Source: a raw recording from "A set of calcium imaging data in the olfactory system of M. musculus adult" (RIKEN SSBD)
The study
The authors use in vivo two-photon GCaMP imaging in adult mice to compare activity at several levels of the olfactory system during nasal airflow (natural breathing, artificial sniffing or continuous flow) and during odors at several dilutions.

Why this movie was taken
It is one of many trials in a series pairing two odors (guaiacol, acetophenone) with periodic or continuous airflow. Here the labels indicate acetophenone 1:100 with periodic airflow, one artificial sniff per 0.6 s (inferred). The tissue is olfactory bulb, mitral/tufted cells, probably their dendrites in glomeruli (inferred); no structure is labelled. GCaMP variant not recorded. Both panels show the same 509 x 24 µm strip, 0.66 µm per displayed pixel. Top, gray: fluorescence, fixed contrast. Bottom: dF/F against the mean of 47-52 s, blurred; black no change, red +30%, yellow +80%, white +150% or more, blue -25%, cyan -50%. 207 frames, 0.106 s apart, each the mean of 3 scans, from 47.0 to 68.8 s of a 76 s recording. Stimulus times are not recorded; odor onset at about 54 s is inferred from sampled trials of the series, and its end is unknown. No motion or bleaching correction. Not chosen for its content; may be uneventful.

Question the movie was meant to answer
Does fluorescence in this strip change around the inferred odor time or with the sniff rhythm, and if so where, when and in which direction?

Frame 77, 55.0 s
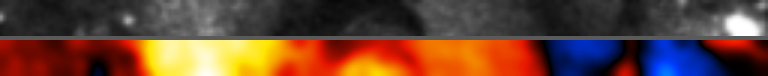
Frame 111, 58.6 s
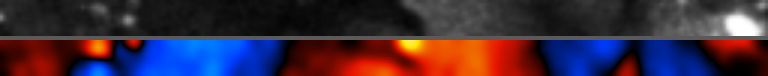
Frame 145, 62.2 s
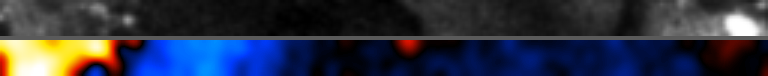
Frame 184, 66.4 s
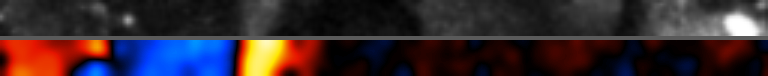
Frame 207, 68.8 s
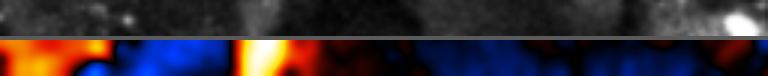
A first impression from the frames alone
The far end skips one burst at inferred odor offset and restarts at a different sniff phase. Seen: the far-end kymograph shows a burst about every 0.6 s up to about 60.1 s, a silent gap that falls to or slightly below baseline near 60.5-60.9 s, then regular bursts again from about 61.05 s. The interval is about 1.0 s, neither one nor two periods. Earlier notes found that the gap-flanking rhythm held its timing and that a repeat trial showed the same skip. Inference: odor reaches these sensory neurons by a different route after the valve closes, such as desorption from mucus or tubing on another phase of the air pulse, or a different drive (early versus late input, post-inhibitory rebound) takes over. Bursts with constant phase before and constant phase after argue for a switch between two states rather than gradual weakening.

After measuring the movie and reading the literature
After acetophenone, one bulb patch fires off-beat
In both of two trials, when a train of acetophenone pulses ended, one end of the imaged strip of mouse olfactory bulb missed its next beat. It then kept bursting once per artificial sniff about 0.4 s later (or 0.2 s earlier) in the cycle, while the far side of the strip kept time; the cause is untested.

No odor or pressure trace comes with these films, so the cause cannot be tested; what follows is a measured timing switch and an inferred reason.

The left end of the strip, probably a glomerulus, follows each artificial sniff weakly in clean air and strongly with odor. In both of two acetophenone trials it fires ten odor bursts, misses its beat (interval 0.98 and 1.02 s, otherwise 0.60±0.02 s) and resumes. The first reader's timing is right; the gap reaches baseline, but a dip below it is not shown in this trial.

The resumed bursts sit 0.41 s later, or 0.19 s earlier, in the sniff and stay there to the end of the film. Before odor, the lag behind a reference region never left a 0.03 s range in nine windows; afterwards it is +0.25 to +0.27 s. The lag settles over 1-2 s. All 7 columns at the left end move and all 9 at the right end hold to 0.02 s, so the air rhythm did not jump. The middle is mixed: one acetophenone-driven region lags 0.1 s briefly, and two suppressed regions later beat late.

The switch is absent in 2 of 2 guaiacol trials, although dilution differs too, and in 2 of 2 continuous-air trials there are no bursts after odor. The projection along the strip's short axis, three-scan averaging and display smoothing act equally on every region and movie, at 5.7 samples per sniff; they cannot move one region's phase and not another's. The 22 s excerpt hides what follows 68.8 s.

The late burst has the odor burst's shape, map and 0.88-0.94 of its size. I favour acetophenone left in or near the nose and reaching receptors between air pulses (about 45%). Measurements against it: the patch beside L1 and region R stay above baseline after acetophenone in continuous air, L1's drop there also follows guaiacol, and region D does not switch. Rebound or a late neural drive is next (30%), then off-beat leakage of odor from equipment (18%).

The nearest paper opened, PMC6597857, reports small transients after odor from incomplete clearance; the phase change beside steady regions is what remains new. Persistent OFF responses are known (PMC13066794). The two-state reading is supported in timing only; 'sensory neurons' is not. The probable source, Iwata et al. 2017, was not readable and may show this. One field, probably one mouse, limits any wider claim.

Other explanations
1. Receptor or circuit rebound, or a late drive taking over, about 30%. For: suppression of M to about 0.5 and pulse-free rebound of R; L2's ordinary sniff component is near zero at first after odor (-0.06, 0.06). Against: burst size and map match direct odor drive. L1's sniff coefficient is unstable in the same fit (-0.28, 1.16), so replacement is shown for L2 only.

2. Delivery equipment leaking odor off-beat after the train, about 18%. For: one odor line, no stimulus trace. Against: nothing decisive; the steady reference tests air, not odor.

3. Airflow phase step: rejected. E does not move and 9 of 9 right-side columns move 0.02 s or less.

4. Random skip, duplicated frames or movement: rejected. Same step twice, no duplicates, shift of at most 0.25 displayed pixel.

5. Indicator decay hiding a burst: rejected; the trace reaches baseline in the gap, and a decay cannot move phase for 8 s.

6. Different cells within the patch: disfavoured by the map correlation, not excluded below resolution; with other causes about 7%.

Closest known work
Nearest opened: PMC6597857 (passages). Artificial inhalation with two-photon bulb imaging; small transients just after odor likely reflect incomplete clearance from in front of or inside the nose. Same: residual inhalation-locked responses after odor. Left as new: the response is nearly odor-sized and moves to another sniff phase while simultaneous neighbours do not.

PMC13066794 (passages): mouse glomeruli show persistent inverted OFF responses and rebound after suppression. Same: R and M. Differs: no sniff-phase analysis in the passages read; L1 is an ON patch.

PMC3578271 (passages): OFF responses in juxtaglomerular neurons, freely breathing, transient at offset.

PMC3027679 (passages): nasal flow rate reshapes bulb responses; no matching phase switch in the passages read.

PMC3626767 (opened, keyword search gave no match; abstract) and PMC4208450 (abstract only): retronasal odor drives glomeruli.

PMC5179112 (abstract only): respiration gates mitral-cell-layer responses.

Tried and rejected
A fixed period of 0.606 s gave false drift; the fit gives 0.600 s and phases were recomputed. Fixed-threshold onsets miss bursts in guaiacol and continuous-air trials; peak prominence finds ten odor pulses in all six movies. Not kept: a gap below baseline in this trial; replacement of the sniff drive in L1; an instantaneous switch (the lag settles over 1-2 s); 'sensory neurons' (metadata infers mitral/tufted dendrites). My earlier statement that neighbours as a whole keep time was too wide: D lags 0.1 s briefly and R and M shift; only x 540-719 holds throughout. F (x 650-710) is not a clean reference in guaiacol, where it lags about 0.07 s early after odor, so E was used.

